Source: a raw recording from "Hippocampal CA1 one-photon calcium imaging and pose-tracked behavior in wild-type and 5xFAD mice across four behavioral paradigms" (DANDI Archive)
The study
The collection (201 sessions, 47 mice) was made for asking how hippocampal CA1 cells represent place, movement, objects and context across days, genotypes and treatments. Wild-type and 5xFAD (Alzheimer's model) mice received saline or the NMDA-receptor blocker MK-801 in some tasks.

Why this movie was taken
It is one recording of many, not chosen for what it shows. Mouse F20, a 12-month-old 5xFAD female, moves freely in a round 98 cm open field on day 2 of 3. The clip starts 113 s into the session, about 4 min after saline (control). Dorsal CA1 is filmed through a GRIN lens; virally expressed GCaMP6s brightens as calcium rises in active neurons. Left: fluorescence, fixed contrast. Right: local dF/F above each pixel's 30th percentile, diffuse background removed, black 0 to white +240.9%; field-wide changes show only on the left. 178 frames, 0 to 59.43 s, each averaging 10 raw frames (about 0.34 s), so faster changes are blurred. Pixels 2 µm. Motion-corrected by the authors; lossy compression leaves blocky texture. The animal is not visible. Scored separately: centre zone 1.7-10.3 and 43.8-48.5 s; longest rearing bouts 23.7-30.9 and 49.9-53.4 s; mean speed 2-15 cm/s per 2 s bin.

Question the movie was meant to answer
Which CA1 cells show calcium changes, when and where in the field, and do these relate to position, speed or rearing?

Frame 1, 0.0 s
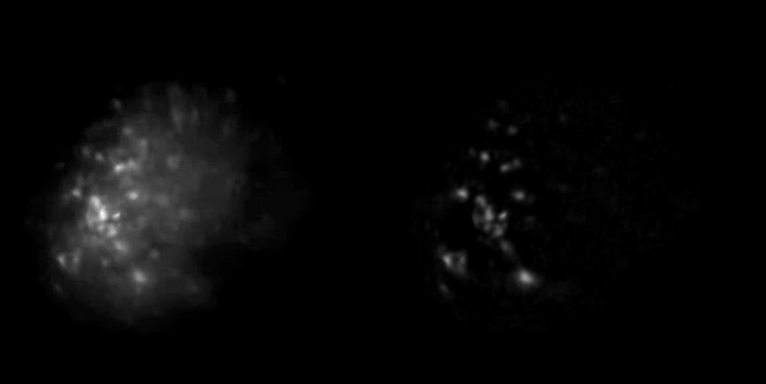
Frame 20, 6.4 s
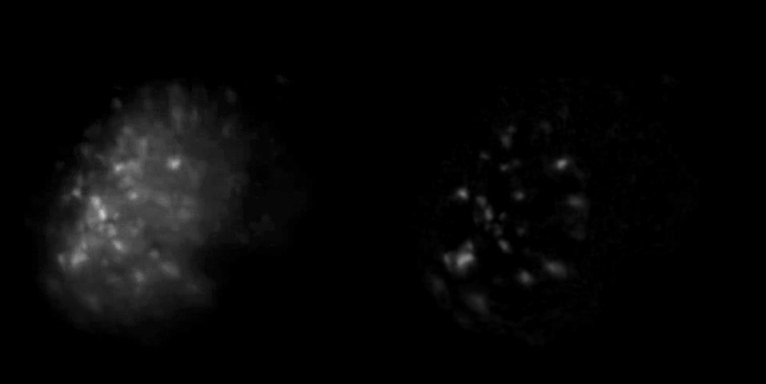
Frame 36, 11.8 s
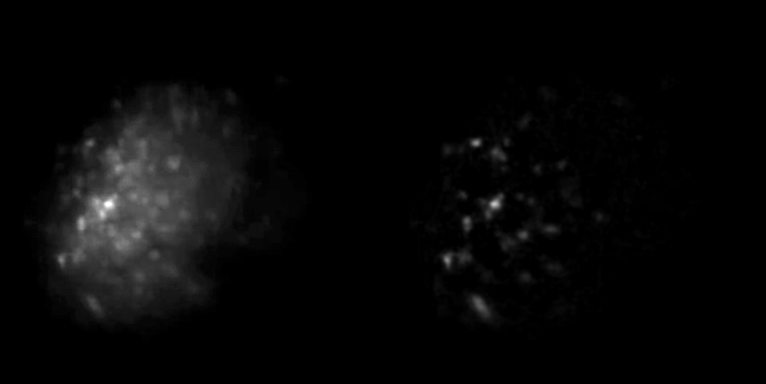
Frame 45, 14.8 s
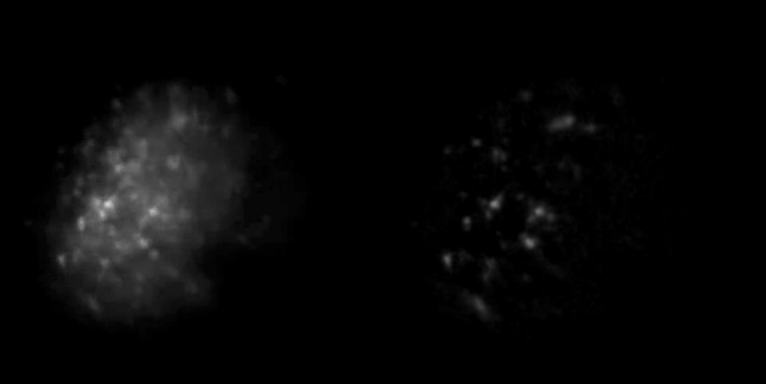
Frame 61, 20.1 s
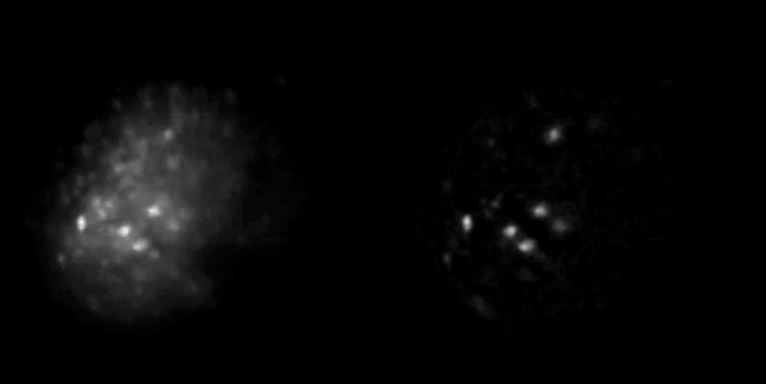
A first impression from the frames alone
Part of the ensemble active at 0 s seems to return together at 55-59 s. Seen: three of the most prominent sources at 0.0 s have matching positions late in the clip. The soma that rises at 55.4 s just above the compact bright cell lies where the cluster's brightest soma was at 0.0 s. The soma that joins by about 57.4 s lies where the cluster's upper element was. The lower source at 58.8-59.4 s lies where the strongest starting soma was. In between, all three fade into the background. The notes linked only the lower source. Inference: a partial assembly may be re-engaged, as if the mouse returned to a place or state. Overlapping neighbours and chance matches in a crowded area remain possible, and the late members start over about 4 s rather than together.

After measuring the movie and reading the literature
Three early-active brain cells fire again, perhaps independently
In one minute of hippocampal imaging in a freely moving mouse, 3 of roughly 11-24 cell-like spots glowing at the start brightened again one after another in the last five seconds, which is not clearly more than chance and does not show that a group of cells came back.

The decisive tests could not be run: comparing tracked position and heading at the two times, and looking for more joint returns over the whole session. Those that could be run do not establish a returning assembly, and some lean towards one.

Seen. Three of 21 sources bright at 0 s have late onsets within 1.0-1.4 px (2-3 µm) of the same places, with drift under half a pixel; this is far closer than random placement gives (P=0.0006). All three fade to about baseline by about 30 s. The lower soma's identity is secure. The two cluster cells match in position, but their shapes fit other somata as well, and a further source sits just above the first. The signals are in the raw panel and unsaturated, so projection and averaging did not make them. The excerpt does hide the early onsets and whatever followed 59.4 s.

Is it a group? Three shared cells are what the two set sizes predict (2.2-3.2; P 0.38-0.65). A null that keeps each cell's and each epoch's activity expects 1.3-1.8 (P 0.13-0.23). The population pattern does not return (r about 0) and 14 of 17 late sources were not starters. The three start at 54.7, 56.4 and 58.4 s, not together.

Against this reading, the start-late overlap ranks 7 of 36 epoch pairs and is the start set's largest, or tied largest, with any epoch. Circular shifts, which ignore the late rise in activity, reach P 0.022 at one strict threshold. The window was chosen after seeing the match. Power is low: four or five shared cells would have been needed.

In the same mouse a day later the field registers at zero shift. The trio does not recur, but the two cluster cells both rise at 10.8-11.4 s. They also fire apart, at 31.2 s and at 3.0 and 50.4 s. One coincidence is suggestive at most. No start set returned together in any of five other movies, four of which had too few cells.

The mouse was in the middle and centre zones early and by the wall late. That does not favour place return, but the cells began firing before the clip. Cause is untested.

The best account, at about 65%, is single CA1 cells re-firing on their own drives; a linked pair or trio remains possible. Partial return of CA1 ensembles is already quantified in PMC9793868, so nothing new is left. The record does not report this event and no source paper was found.

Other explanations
1. A small linked subset, sharing a place or state input, re-engaged: about 20%. For: the leanings listed above; the two cluster cells were active together at 0 s, rose 1.7 s apart at 54.7-56.4 s, and on day 3 both rose at 10.8-11.4 s (the upper cell's core is clipped near 255 there, but its rim rises from 160 to 200). Against: on day 3 they also fire apart (first at 31.2 s; upper at 3.0 and 50.4 s); the lower cell shows only one weak day-3 event, 4.7 s; one coincidence among 2-3 and 3 onsets in 59 s is not rare (my rough estimate, about 0.1-0.2). Behaviour differs: middle then centre zone at 0-10.3 s, by the wall at 50.3-59.4 s; weak, since the first onsets precede the clip.
2. Wrong identity of one or both cluster cells: about 10%. For: shape does not discriminate, a source lies just above the first. Against: positions within 1.4 px.
3. Light spread from late bright neighbours: about 3%. Separate round peaks; the first cell rises one frame before (81,222), 21 px away.
4. Processing artefact: about 2%. The signals are in the raw left panel, with no saturation at the three sites in the main clip and drift under 0.5 px. The 30th-percentile baseline and background subtraction cannot create them. Averaging 10 frames blurs onsets by 0.34 s, far less than the 3.7 s spread. Excerpting does matter: the early onsets and any continuation after 59.4 s are cut off.

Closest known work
Nearest: PMC9793868 (opened, passages): mouse CA1 one-photon imaging; NMF ensembles from day 1 context reappear with similar members on day 2 (matching score 0.288 in controls). Same: partial return of co-active CA1 cells. Differs: across sessions, whole populations, quantified. Nothing in the present finding remains as new.
PMC12517686 (opened, passages): CA1 ensembles synchronous within about 25 ms; here the spread is 3.7 s.
PMC8775446 (opened, passages): place-field formation in mouse CA1; ordinary reason for single cells to re-fire.
PMC12405281 (opened, passages): 5xFAD CA1 miniscope with network-spike measures; no ensemble return seen in the passages.
PMC13558906, PMC12933062 (abstracts only): CA1 place coding in 5xFAD; lack of topography.

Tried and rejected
Chance position match: rejected (P=0.0006). Shape as proof of identity: not discriminating for two of three cells. Population vector return: absent. Circular shift, size-matched and swap nulls: no consistent excess. My first draft said the cells fire on separate occasions on day 3; this was wrong for 10.8-11.4 s, where saturation turned the upper cell's rise into a ring. It also said the overlap was merely within the range of other epochs; it is towards the high end. First registration script failed, redone. Not possible here: CNMF-E on raw data, position and heading at the two times, search of the whole session.

